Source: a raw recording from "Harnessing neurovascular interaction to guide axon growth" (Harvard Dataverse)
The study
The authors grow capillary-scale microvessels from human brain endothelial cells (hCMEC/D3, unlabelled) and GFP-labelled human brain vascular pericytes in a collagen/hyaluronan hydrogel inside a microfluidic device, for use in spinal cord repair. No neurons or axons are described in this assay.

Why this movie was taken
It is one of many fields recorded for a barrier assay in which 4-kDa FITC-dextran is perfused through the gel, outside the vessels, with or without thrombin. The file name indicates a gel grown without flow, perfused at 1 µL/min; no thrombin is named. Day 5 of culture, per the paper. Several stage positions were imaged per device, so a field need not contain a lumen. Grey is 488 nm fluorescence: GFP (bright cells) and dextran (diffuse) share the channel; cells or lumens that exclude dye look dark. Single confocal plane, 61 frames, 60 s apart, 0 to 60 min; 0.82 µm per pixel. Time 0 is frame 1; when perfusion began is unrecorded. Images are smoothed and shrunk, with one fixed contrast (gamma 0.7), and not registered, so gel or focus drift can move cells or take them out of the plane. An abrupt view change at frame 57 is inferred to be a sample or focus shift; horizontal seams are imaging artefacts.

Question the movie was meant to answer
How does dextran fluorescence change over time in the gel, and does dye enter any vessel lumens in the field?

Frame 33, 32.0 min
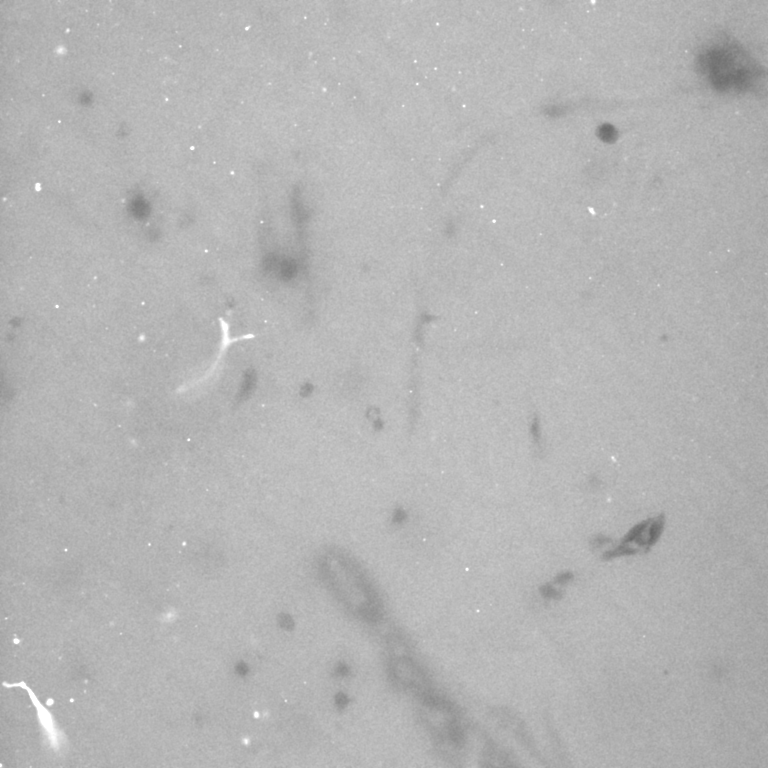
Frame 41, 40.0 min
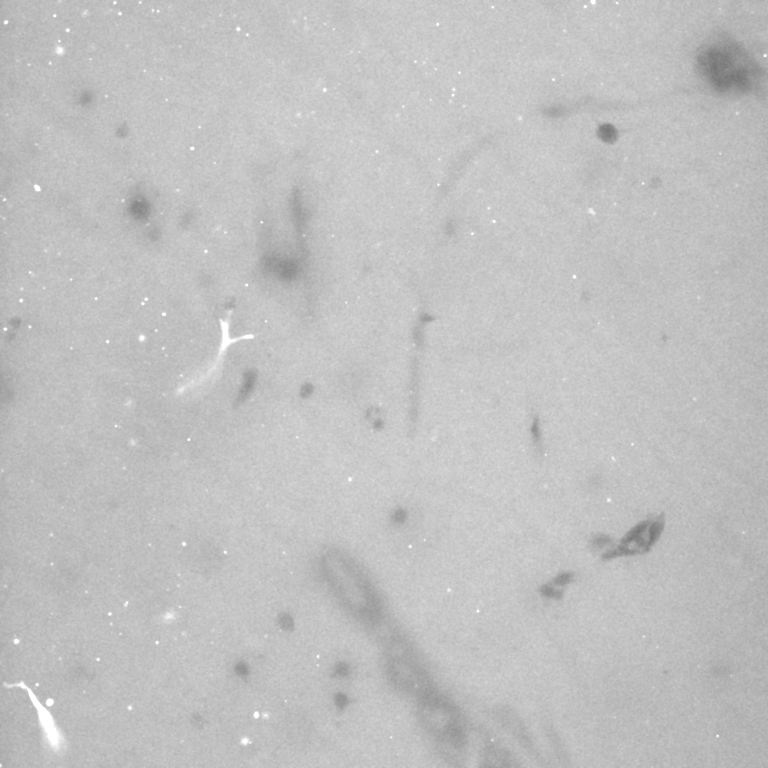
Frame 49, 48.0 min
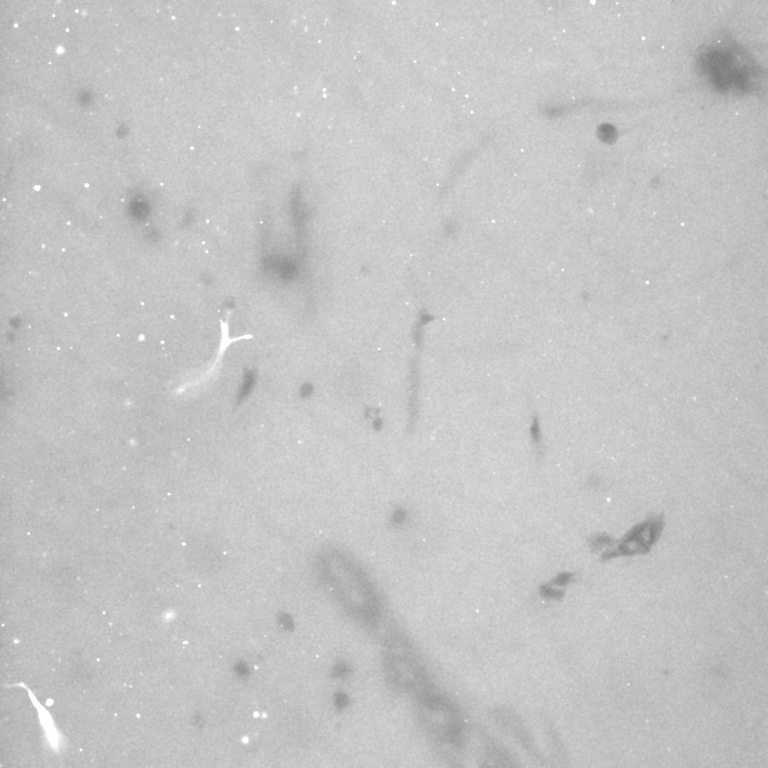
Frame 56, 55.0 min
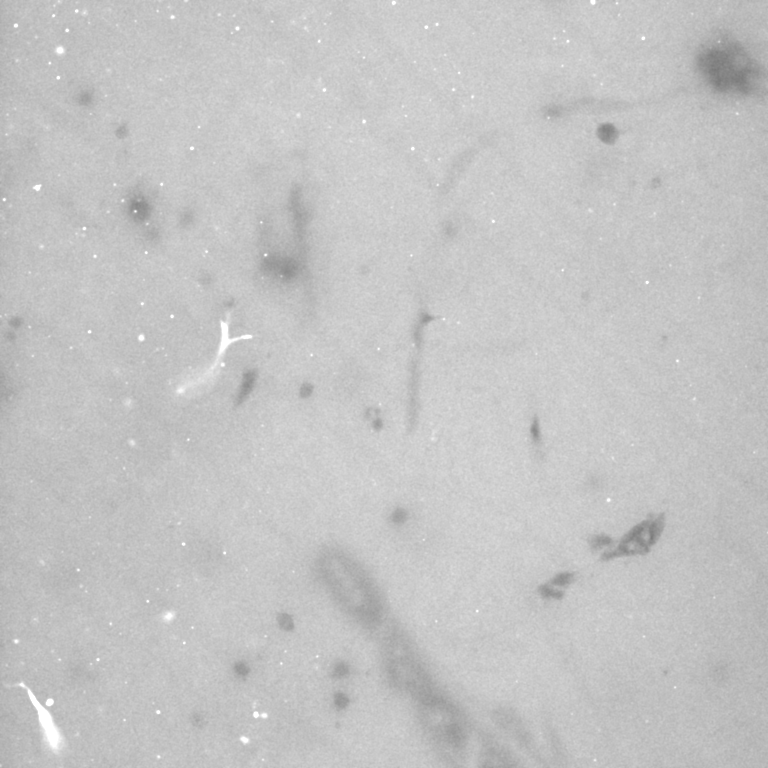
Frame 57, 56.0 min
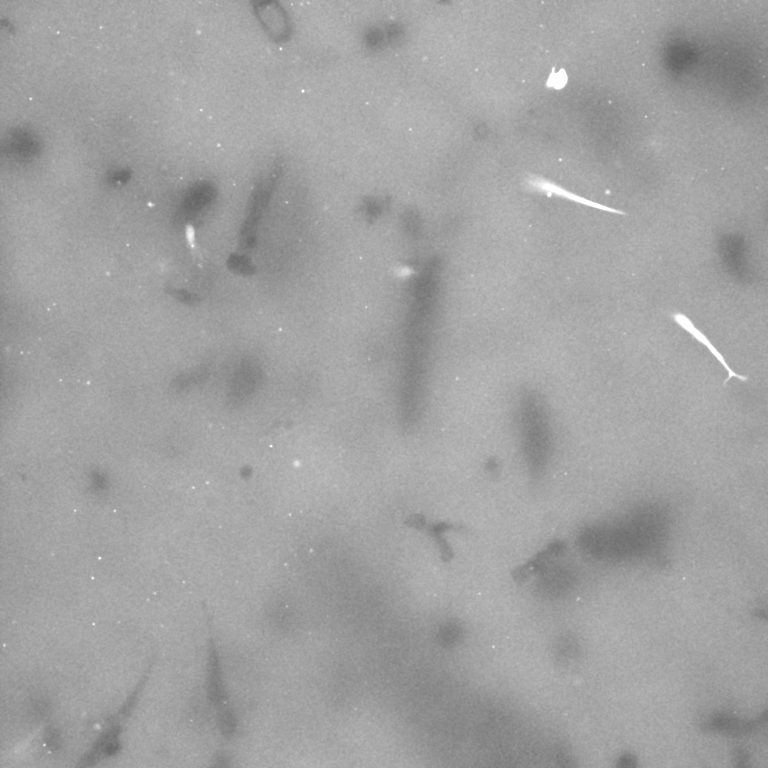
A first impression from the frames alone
Specks travel in one direction and then lodge, hinting at interstitial flow along the initial dye gradient. Seen: one bright speck can be linked from 37 through 39, 40, 41 and 42 min, moving steadily away from the branched-pericyte side and slightly downward. It then stays at one point from 42 to 55 min. A second speck takes a similar path at 40, 41 and 42 min and also stops. A third arrives between 22 and 24 min from the same side and stays. By eye the speed is some tens of µm per minute. The direction matches the early gradient, from the bright side to the dark side. The notes describe lodged and passing specks but no shared direction. Inference: fluid seeps through the gel and carries particles until the mesh traps them, so dye delivery would be partly convective even in a gel grown without flow. Two specks stopping near 42 min, shortly before loading levels off, could mean flow weakened, but some later specks still seem to move, so that could be coincidence. Linking across one-minute gaps is uncertain.

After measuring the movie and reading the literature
Drifting specks show gel flow slowing mid-experiment
Bright specks drift in one shared direction, away from the side where dye first appears, at about one micrometre per second, and slow about fivefold after roughly 40 minutes, near the time the dye stops brightening, in two fields of one device; why they slow is untested.

What failed comes first. The reader's individual specks do not reproduce as described, none of five timed long-lived specks became fixed at 42 min, and there is no burst of lodging then. No test here can identify the cause of flow changes: there is no pump log, pump-off movie or z-stack.

The shared drift is real. In the main movie, forward pairs of specks outnumber reversed pairs in 40 of 40 frame gaps from frame 16 to 56, 1,421 pairs against 546. Bearing is about 15 degrees, close to the earliest dye gradient (6 to 14 degrees). Linking gives 27 late tracks against one with the velocity reversed. Cells hardly shift.

The stronger finding is a slowing, from 61 to 11.5 um/min, a ratio of 5.4 (4.4-6.3). It runs from about 37 to 47 min. Planted specks of four known speeds were read correctly in both early and late windows, 8 of 8, so filtering did not create it. Detection used single frames, not projections, and image smoothing cannot create a bearing. Dye loading bends at frame 42.5 in the same interval.

The second field of this device agrees in 38 of 40 gaps, with two ties, slows 4.6-fold (2.8-8.4) and bends at 43.5; before frame 16 it shows no direction. That is two fields but one device. Of the four other movies, two have almost no specks and two have specks without a clear one-way peak. The claim is therefore limited to this device.

The best explanation is pump-driven fluid carrying particulates. It is expected: the assay perfuses dextran through the gel by design, and "static" describes culture. With about 1 um/s, a 630-um field and an assumed dye diffusivity of 100-150 um2/s, advection would exceed diffusion about 4-6 fold; this is an estimate.

Why flow fell is inferred. Interrupted supply with slow pressure relaxation, known after a syringe pump is switched off, fits both fields. Clogging, diverted flow or a gap beside the gel remain possible. A link to the dye plateau is about even odds: another device also bends, though not to flat. Specks move at about 28 um/min after the view change, so flow recovered or differs by plane.

The passages read in the source report neither specks nor slowing, and its displayed dye images end at 30 min. The nearest opened paper measures interstitial velocity in collagen with bleached dextran (PMC10539030). What is left as new is a quality-control point: stray specks can reveal an unrecorded flow change in one device.

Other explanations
(a) False links or noise: rejected; 40 of 40 gaps forward, 27 tracks against 1 reversed. <0.02.
(b) Stage or gel drift: rejected; cells move <1 px in nearly all sampled frames. <0.02.
(c) Detection or median filter makes the slowing: rejected; 8 of 8 planted speeds read correctly in early and late windows. <0.03.
(d) Flow in a fluid gap beside the gel, not through the mesh: not excluded. Against: speeds are similar across thirds of the field (46-62 early, 10-15 um/min late), and stationary and moving specks share the plane. For: the higher speed in another plane after frame 57. 0.25.
(e) Gradual clogging by trapped particles, or flow diverted around this gel: 0.25. No build-up of newly lodged specks at the slowing was found.
(f) Plateau is ordinary dye equilibration and coincides with the slowing by chance: 0.3. For: n2 also bends. Against: two fields with different dye levels (linear mean thirds 0.68 and 0.40-0.51) bend within a minute; but these are one device, so one event.
(g) Thermal convection or settling: does not explain the match with the dye entry direction or the slowing. 0.03.

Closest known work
Nearest opened: PMC10539030 (opened at passages) measures interstitial velocity in 2.5 mg/ml collagen from the drift of a bleached dextran spot, and covers 1 to >20 um/s. Same: optical flow velocity inside a perfused collagen gel. Different: deliberate dye marking and controlled pressure. What is left as new here: incidental specks serve as the tracer, and they show an unrecorded fivefold slowing in one archived device.
PMC6379421 (source, opened in part): perfuses dextran by design; no speck velocimetry found in passages read.
PMC7617951 (opened at passages): syringe-driven advective-diffusive gradients in collagen, up to about 1 um/s, Pe -10 to 10; steady flow, no specks.
PMC7295764 (opened at passages): spheroids in collagen under 2 um/s flow; different question.
PMC7281095 (opened at passages): flow in a microchip decays exponentially after a syringe pump is switched off, more slowly with air compliance; candidate mechanism, but blood in open channels.
PMC8969162 and PMC6242982: search abstracts only; dye velocimetry in aortic wall, particle tracking in perivascular CSF.

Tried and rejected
Went against the reading: named specks not reproduced and no lodging burst at 42 min; no direction in field18 before frame 16; n2 also has a loading bend; no clear one-way flow in 0725 or 0926, including the left strip of 0725; gradient direction wanders after frame 7.
Method: first map with +/-80 px already showed the peak. Automatic peak search in 3-frame windows failed before frame 19, and sometimes later, and was replaced by mirrored along-flow profiles. The first profile script crashed. The field18 reverse peak and 272 um/min after frame 57 came from the median spanning the view change; recomputed on post-jump frames both fields move mainly within 30 deg of image right. The first field18 hinge (47.5) was biased by the damaged frame 56 and refitted without it.
Processing: detection used each frame, not projections; the movie's smoothing, shrinking and fixed contrast can hide faint specks but cannot give them a shared bearing. One-minute sampling can alias a single track; the pooled displacement peak and its reversed control do not depend on single links.

